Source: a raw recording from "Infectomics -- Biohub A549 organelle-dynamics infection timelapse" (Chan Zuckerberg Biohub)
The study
Live A549 human lung adenocarcinoma cells carrying a fluorescent organelle reporter are imaged in 3D over time on Mantis, a combined label-free and light-sheet microscope, under uninfected, Zika or dengue conditions. With this marker the record lists 12 uninfected fields (wells B1, B4) and 12 dengue fields (wells B2, C4).

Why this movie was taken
It is one of many fields collected to follow organelles during infection, and was not chosen for what it shows. Dengue virus was added at MOI 5. Top: TOMM20 (mitochondria, green), the archive's light-sheet projection, which may not span the whole cell depth; gamma 0.7, fixed contrast, brightest parts can saturate. Bottom: label-free phase of the same field, one plane. A viral sensor (magenta) is listed, but this well shows only background in it, so no channel tells which cells are infected. 33 frames, 28.3 min apart, from 3.5 to 18.58 h after infection (taking the archive's 'hours post perturbation' as the first frame); 0.178 µm per pixel. Bleaching, drift and focus are uncorrected. Fields of one well may overlap.

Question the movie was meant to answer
Do mitochondrial distribution, shape or brightness, or the cells' appearance in phase, change over these hours after dengue virus is added, and if so, when and in which cells?

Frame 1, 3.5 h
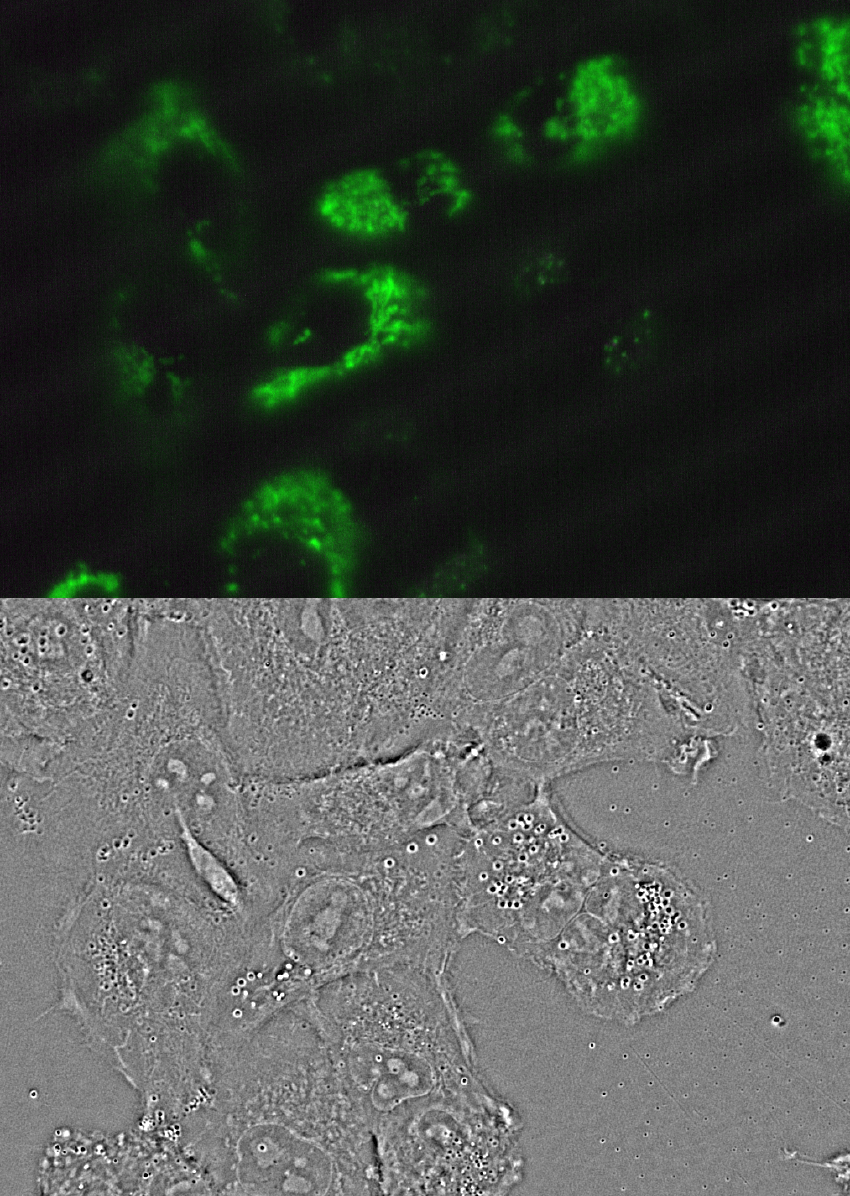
These are A549 lung adenocarcinoma cells, spread in a patchy monolayer with bare substrate beside it. TOMM20 is a receptor of the mitochondrial outer-membrane import machinery, so the reporter outlines mitochondria, which normally move along microtubules and continually fuse and divide around the nucleus. Dengue virus enters by endocytosis and replicates on remodelled ER membranes, which touch mitochondria. In other work its proteins have been reported to promote elongation (NS4B) or to cleave mitofusins (NS2B3), so the network could shift either way. At 3.5 h, known kinetics would place infected cells around entry and early translation, probably before extensive replication.

The cells look well attached, with intact nuclei, clear nucleoli and thin spread margins. The mitochondria are gathered around nuclei, often to one side: in the central cell they form short threads and clumps curving around the nucleus, with a dense arm reaching along its lower flank. The lower cell holds a hazier cap with bright granules. Reporter level differs greatly between neighbours, probably from uneven expression and sampling depth, so dimness does not mean mitochondrial loss. Two adjoining cells packed with refractile vesicles or droplets show only faint TOMM20 puncta. This variety is present at the start and cannot be assigned to infection, since nothing marks infected cells.

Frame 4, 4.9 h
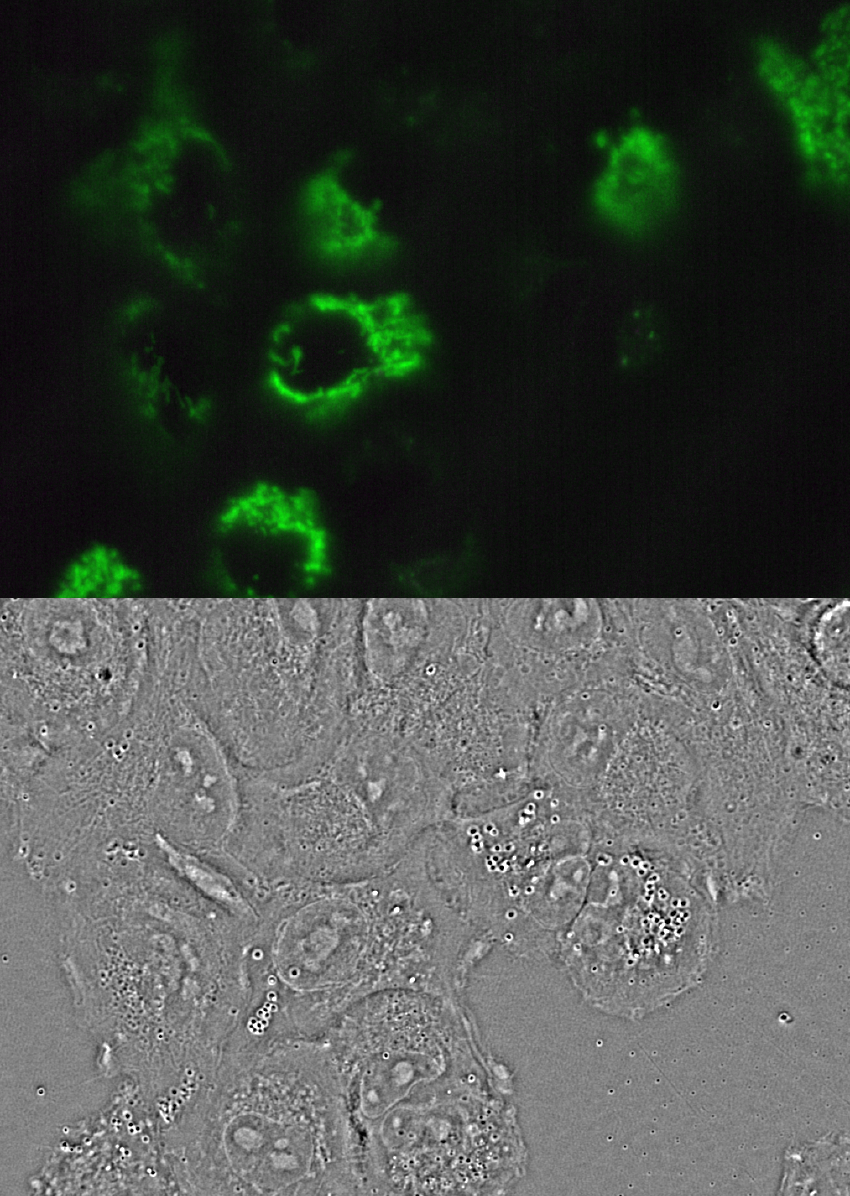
The cells are crawling and carrying their mitochondria with them. The sheet advances into the bare gap beside the two vesicle-filled cells: a ruffled lamella, probably driven by actin polymerisation, pushes across at 4.0–4.4 h, and by 4.9 h thin cytoplasm covers much of it. The bright upper-right cell shifts the same way, its mitochondrial cluster staying beside its nucleus.

In the central cell the arm of mitochondria shortens at 4.0 h, and the network then wraps closely around the nucleus, still densest on one side. Microtubule motors probably redistribute it as the cell reshapes, since the cluster of refractile vesicles near that arm also moves. The upper-middle cell, which had mitochondria on both sides of its nucleus, shows only one group from 4.4 h; the other may have moved or left the sampled depth.

Threads look crisper in the lower cell, but haze fell too, so focus could explain this rather than elongation. Ordinary motility accounts for these changes without infection.

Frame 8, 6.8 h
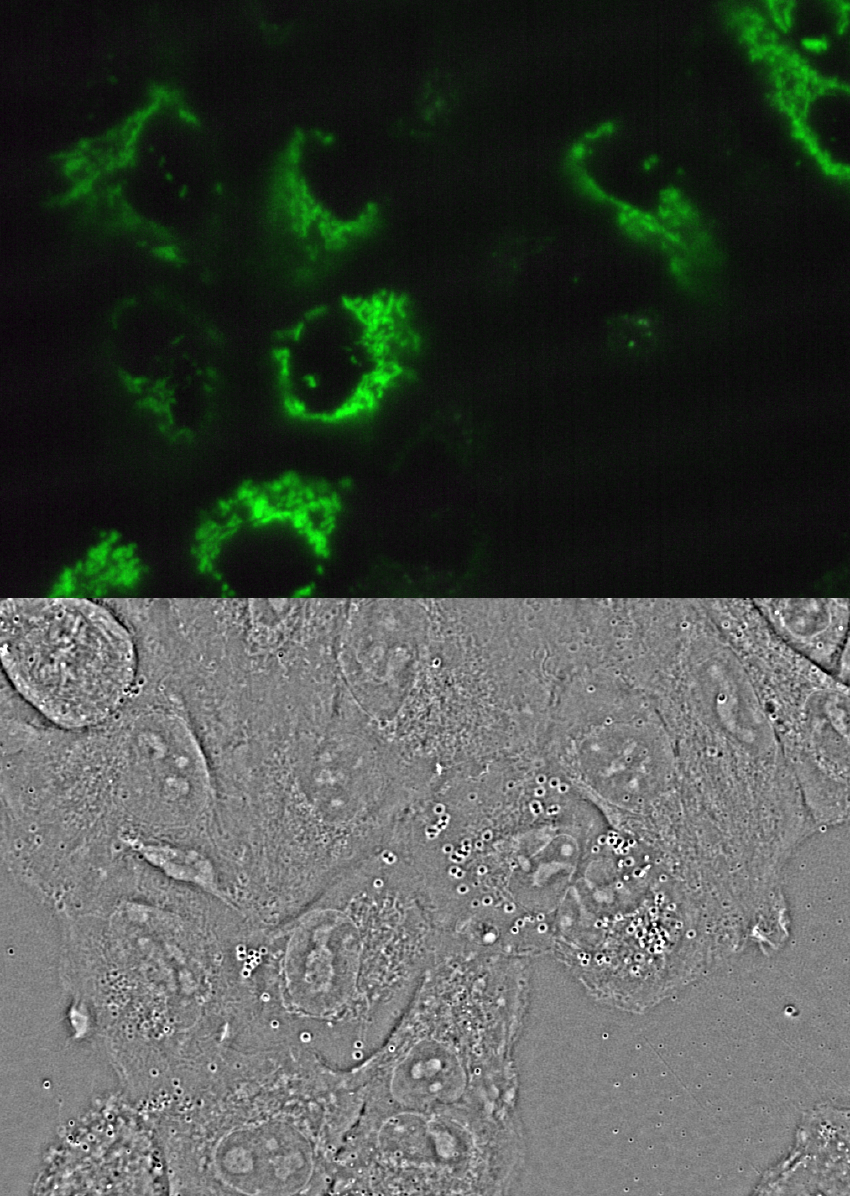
Several cells are rearranging their mitochondria around their nuclei while keeping the network's mass and texture. In the upper-right cell, a compact cluster beside the nucleus unfolds through 5.4–5.9 h into an arc hugging the nuclear edge by 6.8 h. The upper-middle cell's wedge also becomes a crescent. Motor transport along microtubules, coupled to cell spreading or nuclear movement, would fit, although sharper threads in several cells suggest that depth or focus contributes. In the central cell the nucleus tilts and the ring opens and recloses, so this is reversible reshaping; short rods and threads persist, without progressive fragmentation or elongation.

The upper-left cell rounds abruptly between 6.3 and 6.8 h, losing its clear nuclear outline, probably entering mitosis. At the far corner, a cell rounded at 4.9–5.4 h is followed by two adjoining nucleated cells, possibly daughters. In the vesicle-filled pair, refractile bodies disperse as neighbours close the notch. None of this requires infection.

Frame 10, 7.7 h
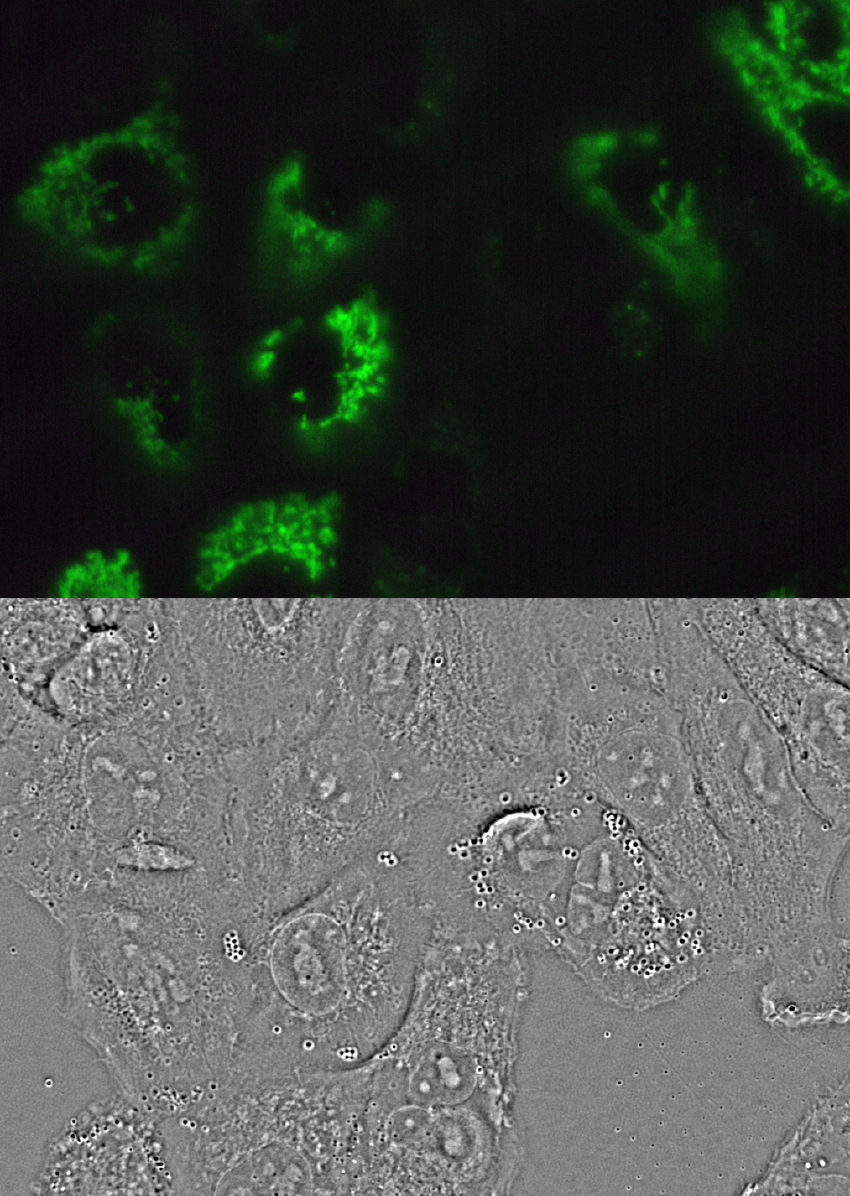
A cell has divided in the dengue-exposed well: the upper-left rounded cell, still a single sphere at 7.3 h, is two apposed bodies with a dark cleft between them by 7.7 h. This supports the earlier mitosis reading, although its TOMM20 signal is too faint to show how mitochondria were shared out.

In the labelled cell below it, the nucleus shifts toward the side where mitochondria were massed, and the wedge becomes a ring of threads around it. Nuclear movement probably helps reposition the network. The central cell does the reverse: its ring thins, leaving a dense mass on one side and a few clumps opposite, another turn of its opening and reclosing. The upper-middle cell dims at 7.3 h and partly recovers, so sampled depth is more likely than loss.

One vesicle-filled cell appears to contract, its refractile bodies gathering near a nucleus now edged by a bright crescent. Nucleoli persist, so this is not clearly death or mitosis. At the right gap, a broad ruffled lamella advances. Nothing here singles out infected cells.

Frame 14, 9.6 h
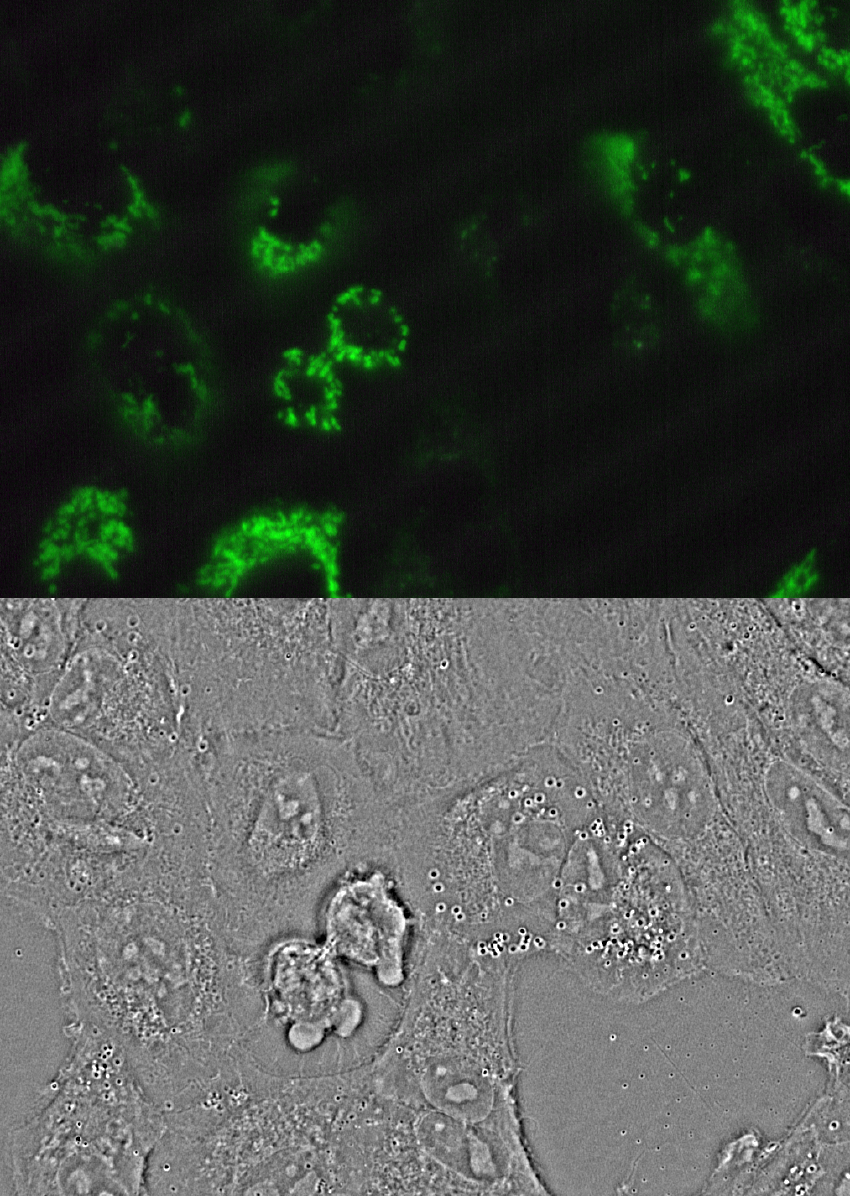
The central labelled cell divides and shares its mitochondria between two daughters. Its network closes around the nucleus at 8.2–8.7 h. By 9.2 h the nuclear outline has gone and the threads at the lower rim have become short rods, probably because the nuclear envelope has broken down. At 9.6 h two rounded bodies joined by a narrow neck each hold a ring of separate rods around a dark centre, probably the chromosomes. In other cells CDK1 activates the fission protein DRP1 in mitosis, so this fragmentation need not reflect dengue. Blebs at the outer ends could suggest apoptosis, but such blebbing is common in cytokinesis, and the even partition favours division.

The earlier divided pair flattens and shows nuclei again. The contracted vesicle-filled cell loses its bright crescent by 8.7 h and re-spreads with nucleoli intact, so that was reversible. The right-hand lamella withdraws. The other labelled cells keep their networks, without a shared shift.

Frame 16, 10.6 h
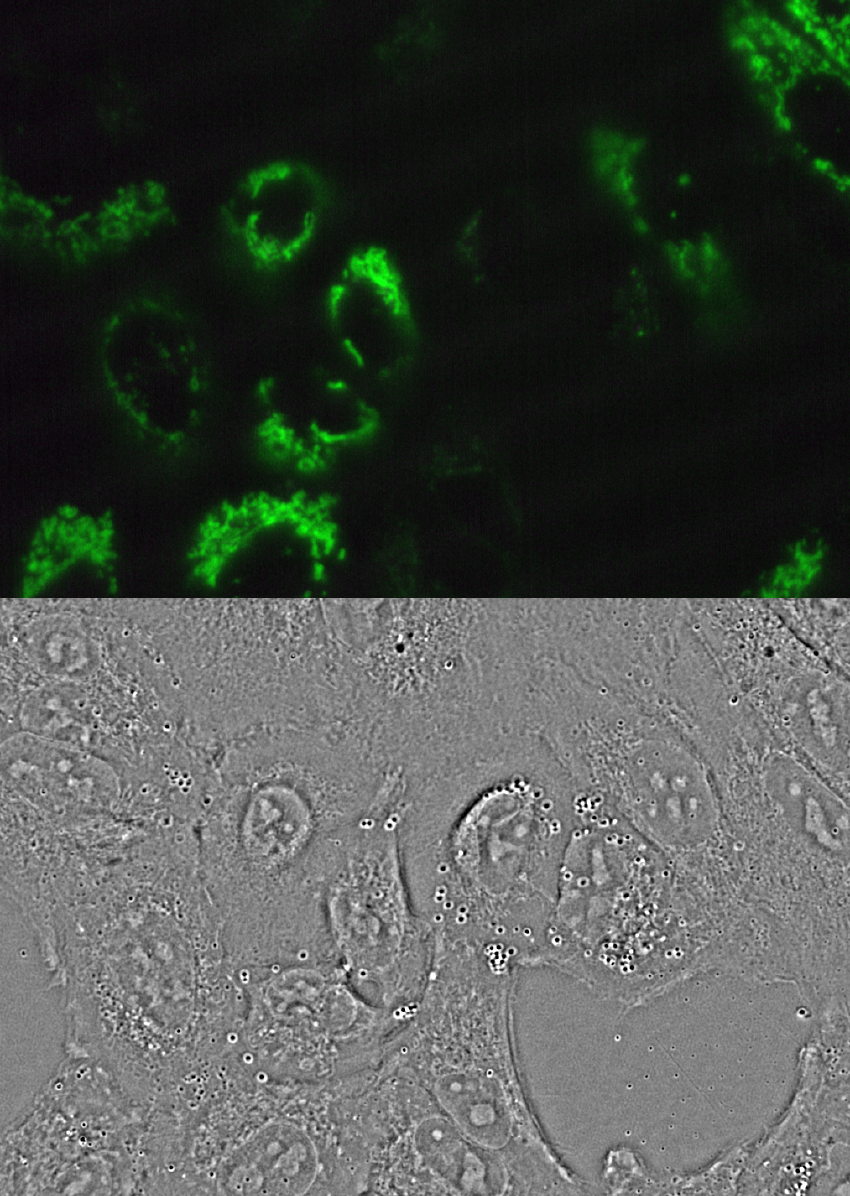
The two daughters leave mitosis and rebuild interphase mitochondrial networks. By 10.1 h their blebs are gone and they have begun to flatten. The separate rods of 9.6 h have gathered into a near-continuous crescent in each cell, on the side away from the sister in the lower daughter and along one flank in the upper. By 10.6 h both daughters show nuclei with nucleoli again, and longer threads lie beside them. Falling CDK1 activity probably relieves DRP1-driven fission so that fusion prevails, though crowding could make rods look joined. This recovery, within an hour, confirms division over apoptosis and makes the fragmentation mitotic rather than viral.

In the labelled cell just above, the angular nucleus becomes round and sharp-edged while its mitochondria close from a crescent into a ring. The central cell did this before dividing, so mitotic entry is possible, but nucleoli remain. One vesicle-filled cell contracts again, its bright crescent returning. The other labelled networks show no shared change.

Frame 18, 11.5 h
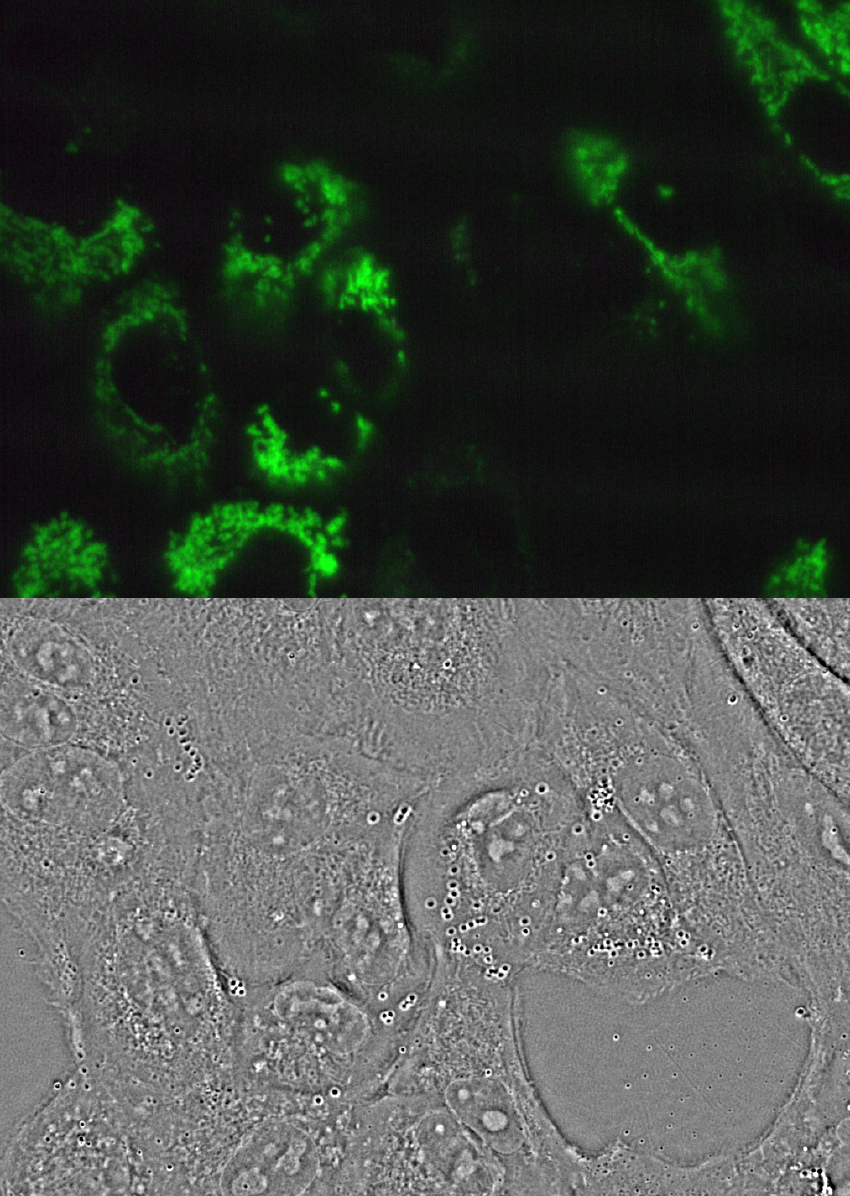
The labelled cell above the daughters returns to a spread interphase shape, so the mitotic entry suggested at 10.6 h is not borne out. By 11.0 h its round, sharp-edged nucleus is broader and fainter in outline with nucleoli still present, and by 11.5 h its mitochondrial ring has opened into an irregular crescent. Transient contraction and re-spreading probably reshaped both.

A labelled cell in the upper-right corner is the likelier candidate for mitosis. Its nucleoli, clear at 11.0 h, are gone by 11.5 h, granular material fills the nuclear area, and its border turns steep, as in the central cell just before it divided.

The two daughters keep most mitochondria at the poles farthest from each other. Long threads edge the lower nucleus at 11.0 h, but shorter pieces predominate at 11.5 h, so elongation after mitosis is not steady; motion or sampled depth could contribute.

In the upper-right cell beside the vesicle-filled pair, whose mitochondria earlier unfolded into an arc, a file of mitochondria, probably moving along microtubules, now links groups at opposite ends of the nucleus. The vesicle-filled cell's crescent fades again and its refractile bodies spread outward. These changes differ between cells, showing no shared dengue response.

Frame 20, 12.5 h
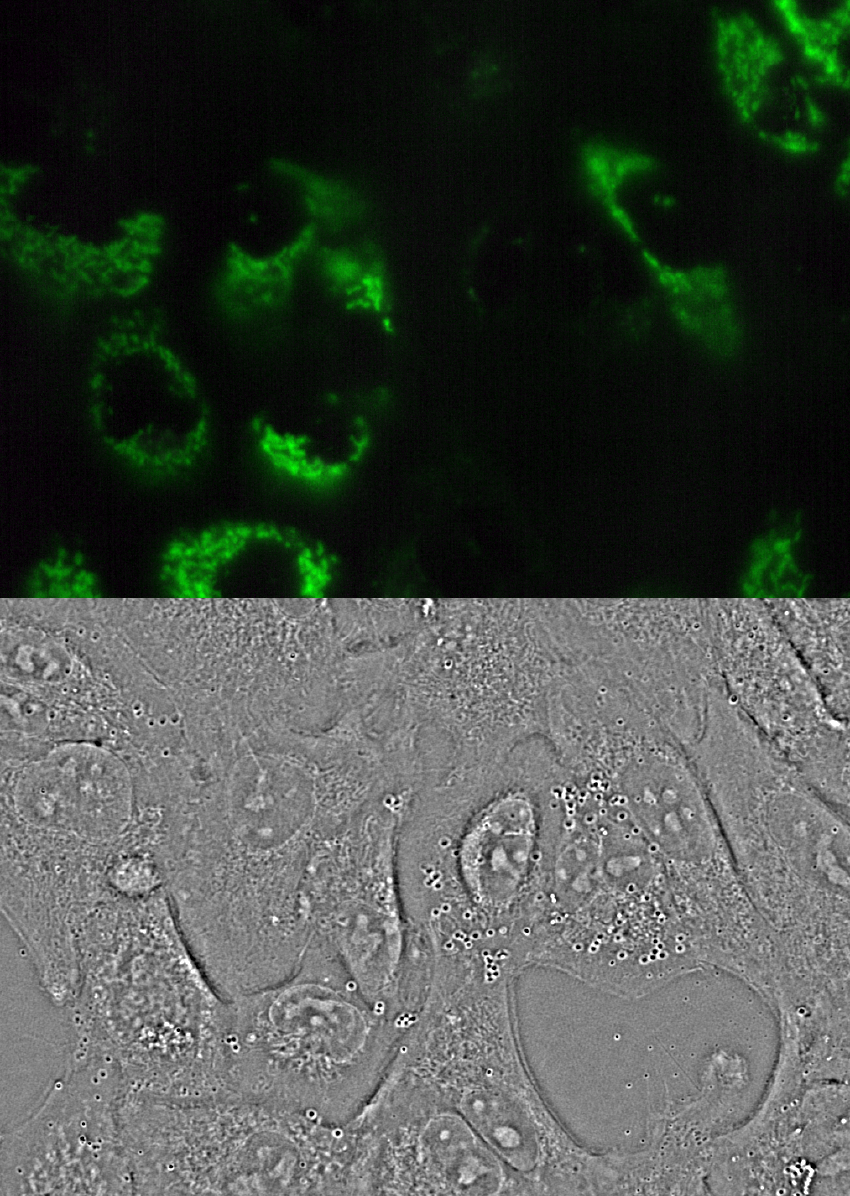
The labelled corner cell probably passes through mitosis, while another cell only contracts and re-spreads. At 12.0 h the corner cell is thick, with a deep cleft against its neighbour, and its TOMM20-marked mitochondria are separate short rods. By 12.5 h it has softened and spread, and mitochondria ring a smaller space that is probably a re-forming nucleus. This matches the central cell's sequence, though any sister would lie beyond the field.

At the top of the field, a cell with almost no TOMM20 signal pulls in at 12.0 h, leaving fine retraction fibres attached to the substrate, and is spread with nucleoli by 12.5 h. No pair appears, so actomyosin tension probably briefly exceeded adhesion.

In the left labelled cell, the mitochondrial ring opens at 12.0 h and recloses with shorter-looking pieces. The cell now looks thicker and its nuclear outline is hard to see, so mitotic entry is possible, though focus could explain both. The upper daughter loses the file along its nucleus, leaving mitochondria at one pole. In the upper-right cell, the connecting file persists. The vesicle-filled cell's bright crescent returns as a nearly complete nuclear rim, with nucleoli intact. No shared mitochondrial shift points to dengue.

